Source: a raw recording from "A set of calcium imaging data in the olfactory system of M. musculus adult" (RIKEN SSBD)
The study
In vivo two-photon GCaMP imaging at several levels of the adult mouse olfactory system, comparing activity during nasal airflow (natural breathing, artificial sniffing or continuous flow) and during odors at several dilutions.

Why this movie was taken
It is one recording of an odor series and was not chosen for what it shows. The mouse is living and tracheotomized. The field is olfactory bulb with GCaMP3 (brighter when calcium rises), inferred to be in mitral/tufted cells, with their dendrites in glomeruli. Odor: propionaldehyde, 1:1000 (dilution inferred from the file name). Artificial sniffing, one cycle per 0.6 s, is also inferred. Both panels show the same 509 x 509 µm field. Left: fluorescence in gray, lightly smoothed. Right: dF/F against the mean of 48-53 s, blurred; black no change, red +30%, yellow +80%, white +150% or more, blue -25%, cyan -50%. 88 frames, 0.429 s apart, 3-frame running mean, from 39.9 to 77.3 s of an 81 s recording. Stimulus times are not recorded; onset near 55 s is inferred from other sampled trials of the series, offset unknown. No motion or bleaching correction; single sniffs are not resolved, and fast flicker or banding may be aliasing.

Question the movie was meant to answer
Does fluorescence change around the inferred odor time, and if so where, in which direction and for how long?

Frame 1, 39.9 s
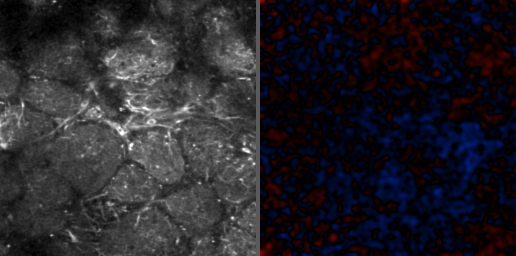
The cells here are probably mitral and tufted cells, the bulb's output neurons, whose dendritic tufts fill the rounded glomeruli packed across this field. Darker seams separate the glomeruli, and bright processes, probably dendrites, run along the seams beside a few ring-like profiles that may be tufted cell bodies. From other work, each glomerulus collects axons of sensory neurons expressing one odorant receptor. Their glutamate excites the tufts, calcium enters, and GCaMP3 brightens, while periglomerular and other interneurons restrain the response. Because sensory neurons can also respond to airflow pressure, sniffing alone may drive some glomeruli. Propionaldehyde should therefore test which glomeruli rise above, or fall below, that ongoing activity.

About 15 s before the inferred odor onset, the bulb shows no strong activation: most of the field lies close to its 48-53 s reference. Activity is not perfectly even, however. A glomerulus right of centre and a small one below centre sit modestly below their later level, while two bright upper glomeruli are slightly above theirs. Patches that match glomeruli suggest that resting input, perhaps airflow-driven, wanders separately in each one, although slow focus drift could contribute. The bright tufts show where indicator and neurites are dense, not necessarily where firing is high.

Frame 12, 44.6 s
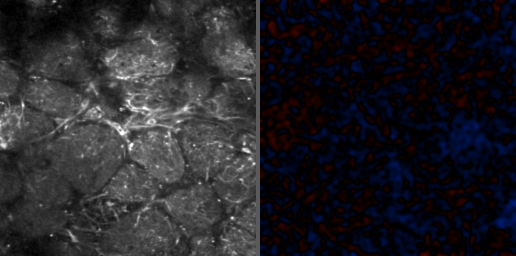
Three or four glomeruli go through a brief, weak activation with no odor expected for another 12 s or so. The central glomerulus and the smaller one touching it from below start to brighten faintly by about 41-42 s, reach about +6-7% at 42.5 s, are fading at 42.9 s and are back near reference by 43.8 s. A glomerulus at the right edge, one in the lower-right corner and the tangle of neurites at lower left rise slightly less with them, to about +4-5%. The glomerulus right of centre stays slightly low throughout and the large one beside the central glomerulus hardly changes, so a whole-field brightness change is unlikely.

Calcium probably rose in the tufts of these glomeruli together, through spontaneous or airflow-driven sensory input, or bursts shared among sister mitral/tufted cells through dendritic coupling and glutamate spillover. Sniff-locked activity aliased by the frame rate could also produce such a swell, and a local focus shift is not excluded.

By 44.6 s the small glomerulus dips below reference again and the upper pair has lost its slight excess, supporting wandering baselines. A later odor response must outlast or exceed this swell.

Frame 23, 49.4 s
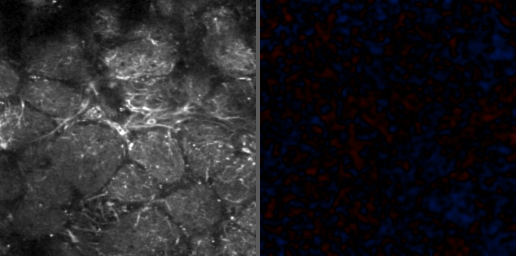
The bulb stays in its resting, pre-odor state: no glomerulus shows a lasting activation, and the tufts and dendrites along the seams look unchanged. The clearest drift is in the glomerulus right of centre, which sits below reference until about 46.3 s, then recovers and is slightly above it at 48.5 s. The small glomerulus below centre goes from a dip at 44.6 s to a faint rise at 48.5 s, while a lower-right neighbour is slightly low at 48.5 and 49.4 s. These opposite, glomerulus-sized shifts fit separate wandering of sensory input or local inhibition, though slow focus drift remains possible.

The weak horizontal rise at 46.8-47.6 s crosses from the central glomerulus into its neighbour, so it is more likely scan-line aliasing or slight motion than activity in one receptor's glomerulus.

The quiet map at 49.4 s is partly built in, because that moment lies within the reference window. It does not show that tonic, airflow-driven firing is absent.

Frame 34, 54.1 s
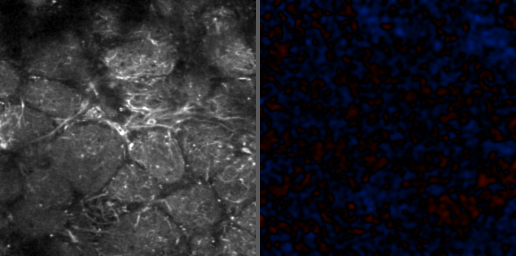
The bulb remains in its ongoing, pre-odor state, with weak activity passing through single glomeruli and none sustaining a strong response. The clearest event is in the central glomerulus, whose tufts brighten faintly across their whole outline at 51.9 s and are back near reference by 52.4 s. The small glomerulus that rose with it at 42.5 s does not join this time and dips at 52.4 s, so the two are not rigidly coupled. Over the whole pre-odor period their fluctuations are nevertheless positively related (correlation about 0.6 here, 0.5 and 0.75 in two other trials of this field), so a partly shared sensory or modulatory input is likelier than chance. The glomerulus right of centre goes from a faint rise at 50.2 s to below reference at 53.2 s, while the lower-right one, low at 49.4 s, is slightly raised at several later moments, including 54.1 s.

Such swings probably reflect fluctuating sensory drive and local inhibition, but aliased sniff activity could produce them too. At 54.1 s the upper-right glomerulus is slightly low, too weak a change to call suppression. No odor response has appeared yet.

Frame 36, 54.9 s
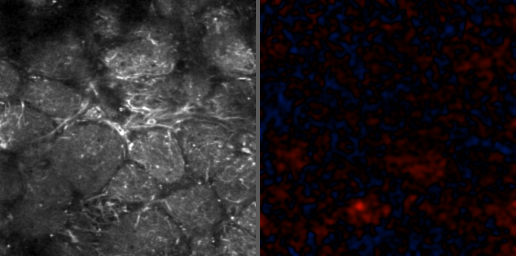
Several glomeruli begin to gain calcium together, probably the first sign of the odor response, close to the inferred onset. At 54.5 s only the central glomerulus shows a faint rise. By 54.9 s its lower half is up by about 5%, and a stronger rise, about +12% on average and near +25% at its peak, has appeared in the tangle of neurites below and to the left of the small glomerulus. Weaker rises appear at the left and lower-right margins, and the upper-right glomerulus has gone from slightly low to slightly high.

If odor has arrived, sensory axons would be releasing extra glutamate onto mitral/tufted tufts, and several receptor types would be recruited at once. The tangle wandered by only about 5% earlier, so its rise favors a new input, whereas the central rise alone resembles its earlier swells. The tangle may lead only because the field is scanned line by line and the odor probably arrived partway through a scan: in two other trials of the same odor, tangle and central glomerulus start together. The running mean includes the following frame, so the true start could be slightly later. No clear suppression is visible.

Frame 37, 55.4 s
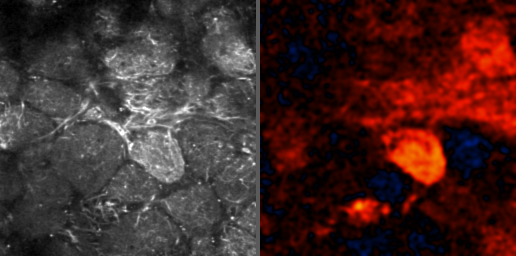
Propionaldehyde has very probably reached the sensory epithelium, because a strong, glomerulus-specific activation now replaces the wandering baseline. The central glomerulus fills to its borders, at about +43% on average, far above its earlier swells, and its tufts brighten visibly in raw fluorescence. The upper-right glomerulus reaches about +30% and the dendrite-rich belt above the centre about +23%, and the lower-left tangle stays active. Sensory glutamate is probably depolarizing mitral/tufted tufts, letting calcium in through NMDA receptors and voltage-gated channels. The belt's diffuse rise may mix several glomeruli, dendrites and out-of-focus light.

The glomerulus right of centre and the small one below centre fall slightly below reference beside the strongest responder. Lateral inhibition through periglomerular or short-axon cells could do this, but both dipped before odor, so persistence must decide.

The earlier half-filled central glomerulus, with its straight horizontal edge, probably reflects onset during a line-by-line scan, not a tuft subregion leading.

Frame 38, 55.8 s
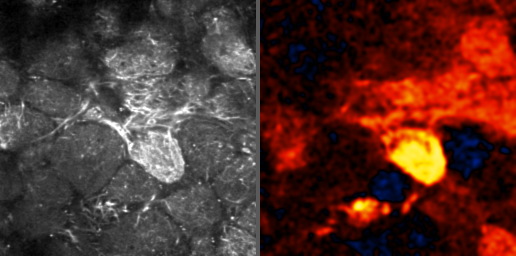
The odor response is still building, and its unequal strength suggests that receptors with different sensitivities to propionaldehyde feed these glomeruli. The central glomerulus doubles from about +43% to about +87%, with its tufts now clearly brighter in raw fluorescence. The belt above it and the lower-right glomerulus also roughly double, to about +43% and +31%, and the lower-left tangle develops a hotter core. The upper-right glomerulus barely gains, from about +29% to +35%, so its input is already leveling while the others grow. Continued sensory release and GCaMP3's slow summation probably both contribute to the central rise, although the running mean also stretches it.

Within the belt, strands now stand out, some meeting the central glomerulus at its upper corners. These are probably mitral/tufted dendrites, perhaps carrying calcium entry from back-propagating spikes. The low gap between belt and glomerulus argues against out-of-focus light alone.

The two adjacent glomeruli stay below reference. Falling while their neighbour rises makes lateral inhibition, or less sensory input, more plausible than random wandering, but the dips, near -5%, are still shallow and brief.

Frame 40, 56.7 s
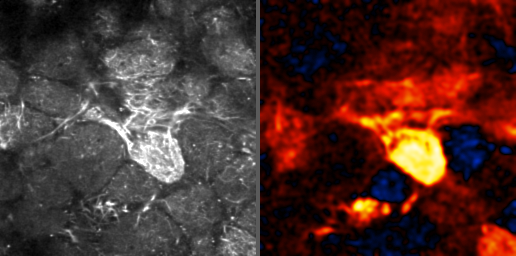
The odor response now separates into lasting and fleeting parts. The central glomerulus peaks near +116% at 56.2 s and has only eased to about +107% at 56.7 s, so a strong propionaldehyde-driven input to its mitral/tufted tufts is very likely. The strands at its upper corners strengthen and stay high as well, which fits dendrites belonging to its own cells. The lower-left tangle and lower-right glomerulus also persist.

The upper-right glomerulus instead holds near +33-35% through 56.2 s, then drops to reference within one step, and the right part of the belt loses half its signal with it. That plateau and sudden loss suggest one bright raw frame near 55.8 s spread by the running mean. Neighbouring structures do not shift, and in two other trials of the same odor this glomerulus shows the same brief early rise, so a short burst, quickly cut off, is much more plausible than tissue movement. The burst could be a single strong volley of sensory glutamate, then curbed by adaptation or feed-forward inhibition.

The two adjacent glomeruli remain low, near -6%, strengthening the case for lateral inhibition or reduced sensory input.

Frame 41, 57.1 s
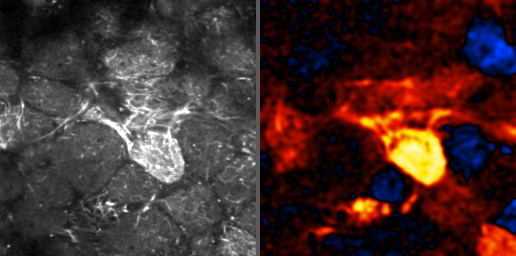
Propionaldehyde now seems to suppress one glomerulus while still exciting another. The upper-right glomerulus falls from near reference to about -15% across nearly its whole outline, and its tufts dim in raw fluorescence. Such a fall suggests calcium-dependent signal before the odor, so its mitral/tufted cells were probably tonically active, perhaps driven by airflow. Its brief excitation is thus followed at once by a fall below baseline. Since it does not touch the strong responder, short-axon cells, which reach many glomeruli (PMC7304284), could carry the inhibition. Reduced sensory input is at least as plausible: in other work, suppressed mitral/tufted calcium was nearly always accompanied by suppressed glutamate input to the same glomerulus (PMC8059884).

The central glomerulus eases to about +100%, while its dendrite-like strands stay steady and the lower-left tangle weakens only slightly. The two adjacent glomeruli stay low, and a patch at the right edge, above the active lower-right glomerulus, deepens. The right part of the belt keeps fading.

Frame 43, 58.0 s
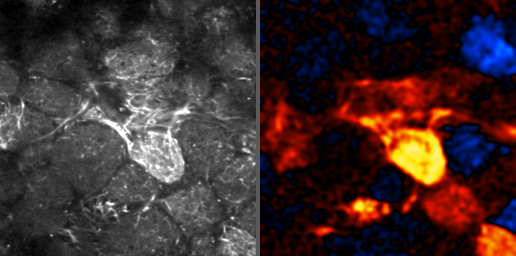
Propionaldehyde now recruits another glomerulus late, while the strongest response is already declining. The glomerulus just below and to the right of the central one, at about +12% at 57.1 s, climbs through 57.5 s to about +22% at 58.0 s, with the rise filling its outline, and the active glomerulus in the lower-right corner strengthens too. Their mitral/tufted cells may receive input from less sensitive receptors, reached as odor accumulates in the mucus; relief from early inhibition could also delay the rise.

The central glomerulus slips from about +100% to just under +90%. With odor probably still present, receptor adaptation, weaker glutamate release or growing inhibition likely trims its drive.

The upper-right glomerulus deepens to about -22% and the one right of centre stays low, near -9%, strengthening the case for lasting suppression. The small glomerulus instead drifts back toward reference. In two other trials of this odor the dip right of centre recurs but that of the small one does not, so being next to the strong responder does not by itself bring suppression. The right part of the belt keeps fading while the dendrite-like strands persist, suggesting separate sources.

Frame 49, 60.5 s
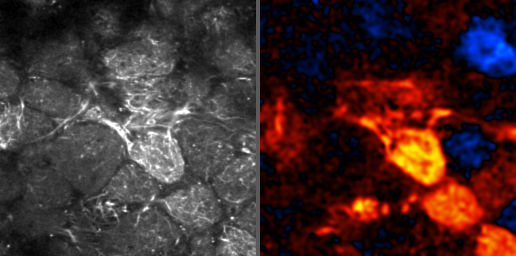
The odor response is shifting from one set of output neurons to another: the strongest glomerulus weakens while the late one gains. The central glomerulus slides steadily from about +87% to about +63%, with no abrupt drop that would mark odor offset, so receptor adaptation, reduced glutamate release or growing inhibition probably trims its input.

The late glomerulus just below it stalls near +19% until 58.8 s, then climbs to about +44% by 60.5 s, its tufts brightening in raw fluorescence. Imaging of glutamate input to mitral/tufted dendrites has shown the same pairing, with adaptation in strongly driven glomeruli and slowly increasing input in weakly driven ones (PMC8059884), so a facilitating sensory drive is a leading explanation. A pause before renewed growth also allows fading inhibition or recurrent excitation among its own cells. The neighbour to its right warms faintly, to about +12%, possibly another late recruit.

The upper-right glomerulus stays near -23% and the one right of centre near -8%, so their suppression outlasts the central peak. The small glomerulus returns to reference or slightly above, and the diffuse part of the left-margin response fades while its brighter neurites hold.

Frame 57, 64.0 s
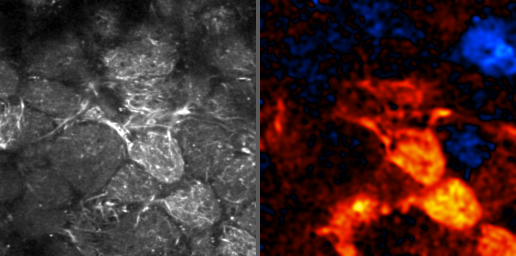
The odor response has now handed over: the late glomerulus overtakes the central one at about 62.5 s, and calcium spreads to more neurites. The central glomerulus eases from about +63% to +45%, and its upper-left dendrite-like strand weakens with it, while the strand at its upper-right corner stays near +46-48% and so may belong partly to other cells. The late one changes little until 61.8 s, then climbs to about +63% by 63.5 s. A process at its left corner brightens in step and joins it, probably a dendrite of its own mitral/tufted cells. Opposite trends in neighbours argue against a simple odor offset; adaptation in one channel and slow recruitment or disinhibition in the other are likelier. Two other trials of this odor show the same crossing trends, so they belong to the odor response, not to drift in this recording.

From 61.8 s a band also extends from the lower-left tangle, around a silent glomerulus, and strengthens. It could be dendrites or a thin slice of another late-recruited glomerulus.

The upper-right glomerulus stays near -24%, so its suppression is not following the central glomerulus's decline. The one right of centre stays low, while the low patch at the right edge recovers and the small glomerulus warms to about +10%.

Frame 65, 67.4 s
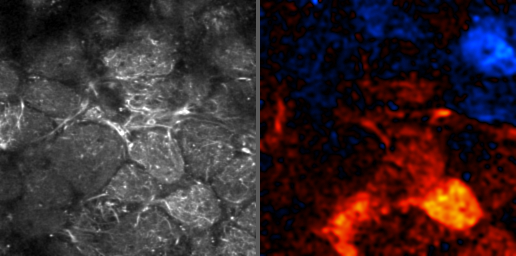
Several odor responses probably begin to end here, one set of glomeruli at a time. The central glomerulus keeps easing until 67.0 s, from about +45% to +30%, then falls to about +16% in one step. The dendrite-like strands and the belt drop with it. The lower-right glomerulus had already been sliding, from about +38% to +22%, and now reaches +15%, while the area just under the upper-right glomerulus goes below reference. Shared timing across separate glomeruli suggests that sensory drive fell, probably at odor offset.

The glomerulus right of centre rises back to reference in that same step. This fits lateral inhibition driven by the central channel, though relief at odor offset would look the same. The upper-right one stays near -26%, so its suppression probably has a different source or recovers more slowly.

The late glomerulus, near +53%, and the lower-left band stay strongly active, perhaps through lingering odor or recurrent excitation. A focus shift is unlikely: silent glomeruli do not change, and two other trials show the same fall within about half a second of this one, with onset delayed similarly, as expected if both follow the odor valve.

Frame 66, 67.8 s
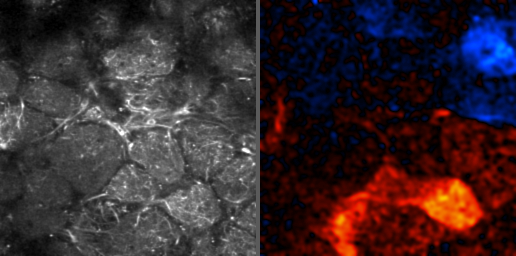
The odor response continues to hand over, as two glomeruli held low early in the response now gain calcium while the central one loses most of what remained. The central glomerulus falls from about +16% to +5%, and the belt and dendrite-like strands fade with it. The lower-left tangle and the lower-right glomerulus also lose about 10% each, so falling sensory drive across several channels remains likely.

The glomerulus right of centre goes from reference to about +10%, and the small one below centre warms to about +17%, most clearly at its upper border. Release from lateral inhibition, perhaps with rebound firing, could lift both, though late excitation is not excluded. The warm strip joining the small and late glomeruli crosses the base of the central one, so line-scan timing may contribute there.

The late glomerulus eases only slightly and the lower-left band persists, so not all drive has ended. The upper-right glomerulus stays near -26%, supporting a separate source of suppression or slower recovery.

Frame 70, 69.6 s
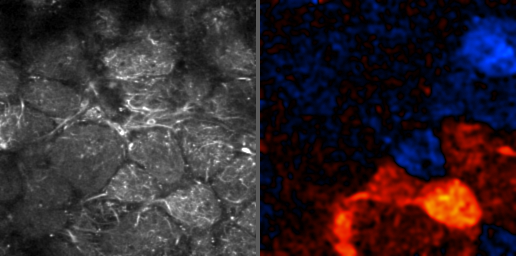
The two glomeruli that responded early, central and lower-right, now swing below their pre-odor level, while later ones stay excited. The central glomerulus crosses below reference at 68.3 s and deepens to about -7%, filling its outline by 69.6 s; the lower-right one follows to about -5%. Such an undershoot suggests that their mitral/tufted cells had tonic activity before odor, perhaps airflow-driven. Probable causes are sensory neurons left adapted, presynaptic inhibition of their axons, or lasting interneuron inhibition and afterhyperpolarization.

The glomerulus right of centre meanwhile climbs to about +14%, and the small one peaks near +23% and holds near +19%. Gains beyond baseline fit rebound or disinhibition better than simple relief. Inverted responses like these, anticorrelated with the odor-driven pattern, have been described in mouse mitral/tufted glomeruli after odor ends, and release of inhibition was proposed there too (PMC13066794). Two other trials show the same reversals, so a focus change is not the explanation.

The late glomerulus stays near +48% and the lower-left band persists, too long for GCaMP3 decay alone, so some drive continues. The upper-right glomerulus recovers slightly, from about -26% to -20%, suggesting that its suppression is slowly lifting.

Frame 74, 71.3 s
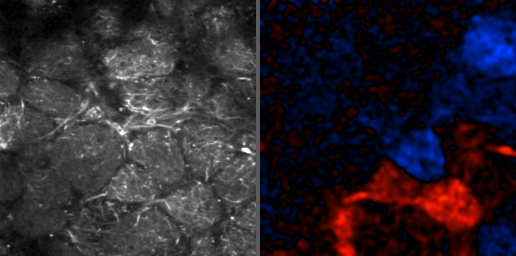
The late odor responses are now winding down, while inhibition or reduced drive deepens in the channels that fired first. The late glomerulus slides smoothly from about +48% to +23%, its tufts dimming throughout the outline. That is probably slower than GCaMP3 clearance alone, so its mitral/tufted cells seem to be losing drive gradually, through clearing odor or fading recurrent excitation. The lower-left band falls by about a third.

The central glomerulus deepens to about -11%, and the lower-right one stays slightly below reference. Persistent afterhyperpolarization, interneuron inhibition or adapted sensory input all remain possible.

The glomerulus right of centre halves from about +14% to +7%, as a transient rebound would, though it declines in parallel with the late glomerulus and could share its waning drive. The small one eases from about +19% to +13%, so its gain is fading more slowly. The upper-right glomerulus continues to recover slowly, to about -18%.

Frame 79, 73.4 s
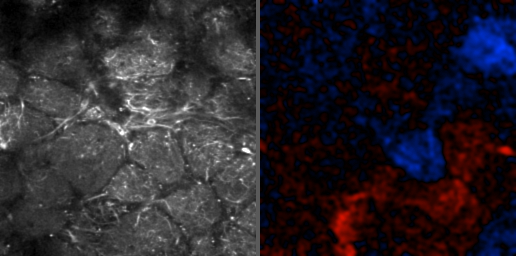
The late odor response continues to run down, while the inhibited channels recover little. The late glomerulus fades smoothly from about +23% to +9%, most steeply before 72.1 s, and its tufts dim in raw fluorescence. Its mitral/tufted cells are probably losing their remaining drive, with GCaMP3 clearance smoothing the decline. The small glomerulus also falls, to about +5%, so its gain is fading too. The lower-left band drops to about +14% and now outlasts its former partner, which favors a separate source of input.

The glomerulus right of centre stops fading and fills its outline again at about +7-10%. That weakens both a brief rebound and waning drive shared with the late glomerulus; lasting disinhibition or wandering baseline input fits better.

The central glomerulus remains near -9%, the lower-right undershoot persists at about -4%, and the upper-right glomerulus is still near -17%. Such persistence, several seconds after the excitation ended, fits prolonged inhibition or adapted sensory input better than a brief afterhyperpolarization. It matches other work, in which inverted activity outlasts the odor in mouse mitral/tufted glomeruli (PMC13066794).

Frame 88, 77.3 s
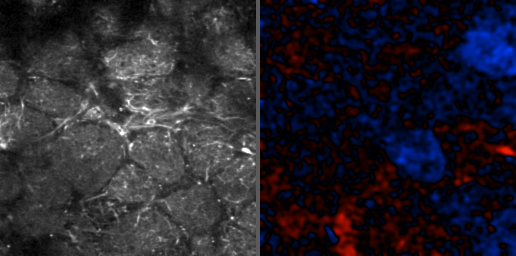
The last strong odor-driven excitation ends here, and the late glomerulus now follows the early ones below baseline. It falls from about +9% to reference by 74.3 s and sits near -6% by 76.0 s, so excitation followed by undershoot recurs in a third channel, as it does in two other trials; adapted sensory input or lingering inhibition could explain it. The small glomerulus hovers near +5-9% until 74.3 s as the late one falls, then fades to reference by 76.0 s, a change too small to separate their drives. The glomerulus right of centre loses its filled outline and becomes patchy.

The central glomerulus stays near -8% and the upper-right one has recovered only to about -15%, some 20 s after falling. Such long suppression probably reflects lost tonic drive or sustained inhibition. Bleaching is not evident, because silent glomeruli end within about 1% of reference.

The lower-left band shortens, but its remaining part holds near +14%. A thin dark strip beside it suggests slight tissue shift, yet the same stretch stays raised in the two other trials, so a slow odor after-effect there is likely.

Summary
Each glomerulus pools sensory axons carrying one receptor. Their glutamate drives calcium into mitral/tufted tufts, while interneurons restrain them. From 39.9 to 54.1 s the glomeruli wandered by only a few percent, partly together, which may reflect airflow-driven input or aliased sniffing. Activation began near 54.9 s. The central glomerulus peaked near +116% at 56.2 s together with dendrite-like strands, then declined steadily, and the lower-right glomerulus and lower-left tangle also rose. Meanwhile the upper-right glomerulus fired one brief burst, then fell to about -15% by 57.1 s and -25% later, and the one right of centre stayed low, through lateral inhibition or reduced sensory drive. The late glomerulus, below the central one, became clear by 58.0 s, overtook the central one near 62.5 s and peaked near +63% at 63.5 s. From about 67 s the central response fell within two seconds to below baseline, probably at odor offset. The late glomerulus returned to reference by 74.3 s. The upper-right one, partly recovered, was still near -15% at 77.3 s.

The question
Yes. Fluorescence changes strongly, in particular glomeruli and in both directions, starting near the inferred onset. The central glomerulus rises for about 13 s, then undershoots by about 10%. The late one rises for about 17 s, and the upper-right one stays low for about 20 s, to the end of the movie. The 54.9 s frame shows the start, 58.0 s shows excitation beside suppression, 67.8 s shows the handover and 77.3 s the lasting decreases. Two other trials of the same odor in this field repeat the onset, the handover, the fall near 67-68 s and the undershoot, and silent glomeruli stay near reference, so focus drift or bleaching explains little of it. The upper-right suppression varies: in one trial it is weaker and develops slowly. Odor times are not recorded and no blank trial was available, so the offset near 67 s and the causes remain inferred.

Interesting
First, excitation passes from the central to the late glomerulus, in all three trials, though the late response is weaker in the other two. Glutamate imaging elsewhere shows strongly driven glomeruli adapting while weakly driven ones slowly gain input (PMC8059884), so one odor's map may change within a single exposure because of the input itself. I am confident of the sequence but not of its cause. Imaging sensory axon terminals alongside mitral/tufted cells, across dilutions, would show whether it begins in the nose.

Second, the upper-right glomerulus is briefly excited, then stays suppressed although it does not touch the strongest responder. It probably has tonic, perhaps airflow-driven, activity that odor removes or interneurons inhibit; reduced glutamate input accompanied nearly all such suppression in other work (PMC8059884). My confidence in the cause is moderate. Stopping airflow, imaging glutamate there and silencing short-axon cells would separate drive from inhibition.

Third, the pattern inverts after the presumed offset: the central glomerulus goes below baseline while the one right of centre, low during odor, rises to about +14%. This repeats in both other trials and resembles the inverted post-odor activity described in mouse mitral/tufted glomeruli (PMC13066794). I am confident of the inversion, but not whether it is lateral inhibition with rebound or separate offset responses. Recorded valve times and optogenetic activation of the central glomerulus alone would test it.

